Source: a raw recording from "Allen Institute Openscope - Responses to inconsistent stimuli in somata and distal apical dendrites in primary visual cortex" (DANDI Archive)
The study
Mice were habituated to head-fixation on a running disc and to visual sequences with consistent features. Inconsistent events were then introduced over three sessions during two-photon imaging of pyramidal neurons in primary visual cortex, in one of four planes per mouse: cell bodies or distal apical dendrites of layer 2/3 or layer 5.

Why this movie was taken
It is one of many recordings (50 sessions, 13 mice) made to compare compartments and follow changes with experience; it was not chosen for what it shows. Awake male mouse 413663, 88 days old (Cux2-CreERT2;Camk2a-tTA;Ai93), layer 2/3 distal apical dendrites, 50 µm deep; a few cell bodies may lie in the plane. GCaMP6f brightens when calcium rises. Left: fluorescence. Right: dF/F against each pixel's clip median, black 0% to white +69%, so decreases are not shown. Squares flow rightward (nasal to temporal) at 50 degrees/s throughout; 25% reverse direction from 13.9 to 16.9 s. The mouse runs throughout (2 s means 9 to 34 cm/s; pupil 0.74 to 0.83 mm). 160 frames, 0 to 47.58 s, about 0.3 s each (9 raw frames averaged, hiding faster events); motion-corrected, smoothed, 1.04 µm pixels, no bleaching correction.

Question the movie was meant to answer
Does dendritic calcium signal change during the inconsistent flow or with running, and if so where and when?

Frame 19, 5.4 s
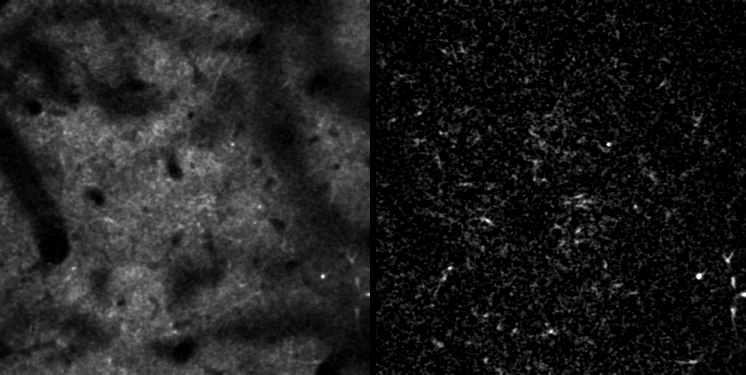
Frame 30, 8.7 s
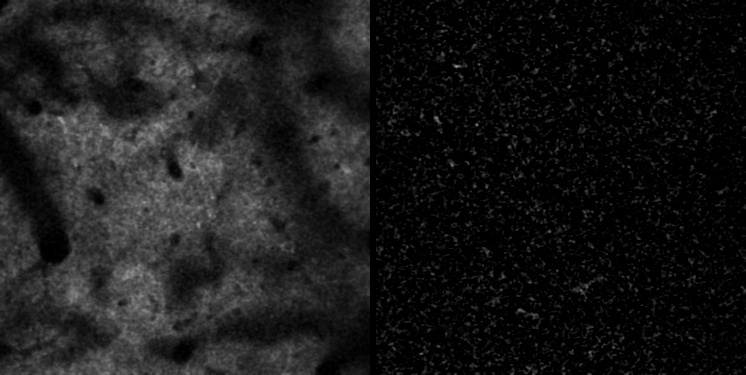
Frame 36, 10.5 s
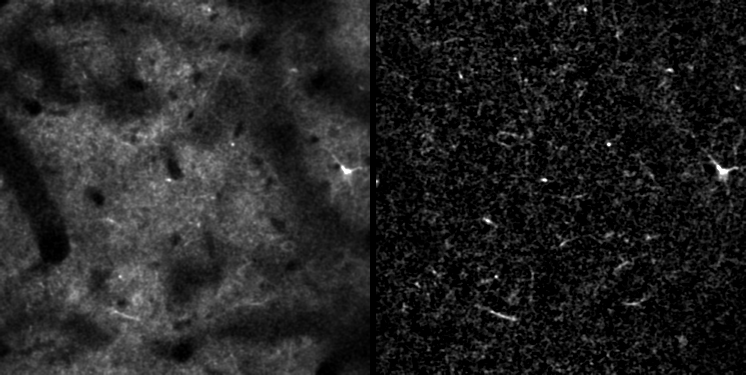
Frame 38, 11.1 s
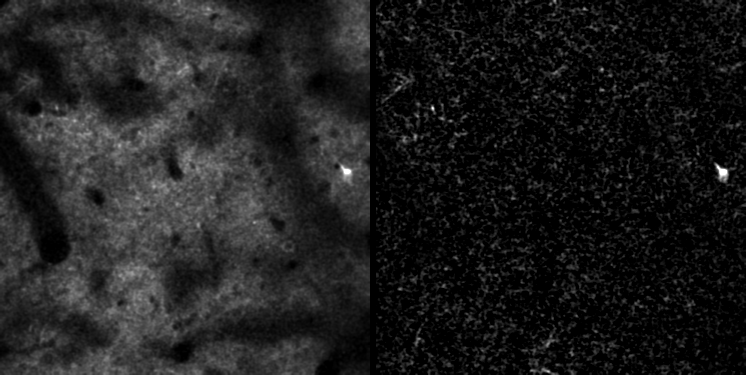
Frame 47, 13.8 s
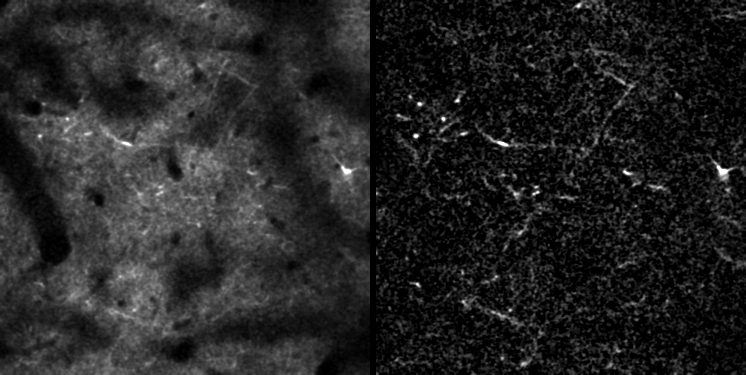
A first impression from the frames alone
One fixed constellation recurs across several of the 'broad' bouts. Seen: a round spot and separate short segments occupy the same places at 1.2, 10.5 and 25.7 s, with subsets at 5.4 and 16.8 s. A short arch further away joins at 1.2, 10.5, 14.7 and 25.7 s. The notes treat 1.2, 5.4, 10.5 and 16.8 s as general coactivation and list the arch-and-node group only at 6.0, 8.4, 22.1, 26.0 and 39.8 s. Inference: part of what looks like broad shared activation may be one tuft or one ensemble recurring, so the 16.8 s activity at the end of the reversal may be an ordinary repeat and not a violation response. A caveat is that the mesh is brighter at 10.5 and 16.8 s, and 16.8 s contains a motion-correction seam, so a repeated axial shift could reveal the same sites.

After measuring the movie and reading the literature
Same scattered dendrite pieces light up together repeatedly
In one mouse's visual cortex, a fixed set of scattered dendrite pieces brightened together, wholly or partly, nine times in 48 seconds and a few times the next day, most simply because they belong to one or two nerve cells whose branches cross the imaged plane, though this was not traced.

Apical dendrites of layer 2/3 neurons spread sideways near the cortical surface, and a thin optical plane cuts such a tree into dots and dashes. One cell firing can then resemble broad activation. What cannot be tested here comes first: no z-stack joins these sites to a trunk, so the cell behind them is inferred.

What is seen is a fixed set of places. A spot and at least seven segments light together in frames 5, 36 and 87. Ranking sites only by brightness in those frames and leaving the events out, 6 of 7 still follow the spot at r>0.4, falling to 10 of 19 in a longer list; mean correlations stay far above about 1490 displaced copies. The set is active at nine onsets: all eight chosen sites in three of nine, only half of them in three, including 16.8 s.

Two corrections follow. The low arch belongs to another group that merely overlaps at 1.2 and 10.5 s. The arch-and-node group shares the map but changes strength relative to the core on day 1; this did not replicate on day 2.

Could processing have made this? Averaging nine raw frames hides order within 0.3 s, so simultaneity is only that fine, and per-pixel median scaling hides decreases. The measurements used the fluorescence panel, where only the spot saturated, in 3 frames. Neither step creates fixed sites. In-plane residuals are at most 0.3 px. Masked axial proxies explain no more than shifted controls, but the test misses an injected 10% plane change. Unmasked components did correlate with the score. The next day, at rest, the same sites recur above displaced controls, though weakly: one frame with five of eight sites, one with four.

The wider inference holds only in part. The constellation supplies most hot pixels at 22.2 and 25.7 s and about half at 1.2 and 6.0 s, but only 5-21% at 5.4 s, 18-39% at 10.5 s and 12-24% at 16.8 s. Most end-of-reversal activity is something else. One of nine onsets falls in the reversal, against 0.56 expected, and running and pupil show no link. With a single reversal, a violation response is neither shown nor excluded.

Shared events across one tuft in awake V1 are established for layer 5, and the authors segmented discontinuous dendrites as one ROI and matched them over days. This is one more example, from one mouse. Its use is practical: group segments before counting broad bouts.

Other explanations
1. Many-cell ensemble with fixed members: about 13%. For: changing A/B balance, sites that follow only loosely. Against: tight coincidence within a 0.3 s frame, branch-like map. Not separable from one or two tufts without tracing.
2. Repeated axial shift revealing the same structures: about 5%. Against: no link to masked vessel-edge proxies on day 1 or at rest on day 2 (R2 0.158, null 95% 0.233); projection on the next-day plane Spearman 0.04, p 0.58. Sensitivity is limited: an injected 20% next-day blend was found (R2 0.254 against 0.206), 10% was not; 0.4 defocus was found, 0.2 was not. For: unmasked low-pass components correlated with the score, rho 0.42-0.45, and frame similarity fell slightly with it, rho -0.22, p 0.004; both can come from the signal itself because the sites were not masked.
3. One tuft with partly independent branches against two overlapping tufts: undecided.
4. In-plane shift or seam: very unlikely; at most 0.3 px on both days; frame 57 seam score 4.4, outside the top 8. Frames 21, 47 and 134 do rank high for row seams.
5. Chance: excluded for the core.

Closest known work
Nearest opened: PMC6974354 (Francioni 2019; passages). In awake V1, separate branches of one layer 5 tuft share widespread events (r 0.92; 0.13 with another cell in their example), about 3% branch-specific, unaffected by running or visual stimulation. Same: separate pieces lighting together in running and rest. Differs: layer 5, sparse label, reconstructed cells; here dense layer 2/3, untraced. Left as new: only this example, in layer 2/3, from one mouse.
PMC8376248 (2021; passages): layer 2/3 V1 ensembles of cell bodies recur over weeks; somata, not dendrites.
PMC10192216 and PMC10860604 (opened): same dataset, discontinuous segments as one ROI, matched over days.
PMC6821494 (Kerlin 2019; abstract only): most dendritic transients in motor-cortex pyramidal cells coincide with global events.

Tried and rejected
Low arch as a member: rejected. Right-hand soma as parent: r 0.02. Whole-frame components as axial proxy: contaminated by the sites, replaced by masked proxies. Mean brightness: Spearman 0.12, p 0.135. Seam at frame 57: not outstanding. Violation, running and pupil links: none found. A/B split on day 2: not found. My own errors: a check's printout was cut off; the 8 sites were chosen with all-frame correlations in view, so a check repeats the test without that choice; the B score printed for session 2 in a check used a transposed site and is not used; the a check half-split shared smoothing and is replaced by a check.

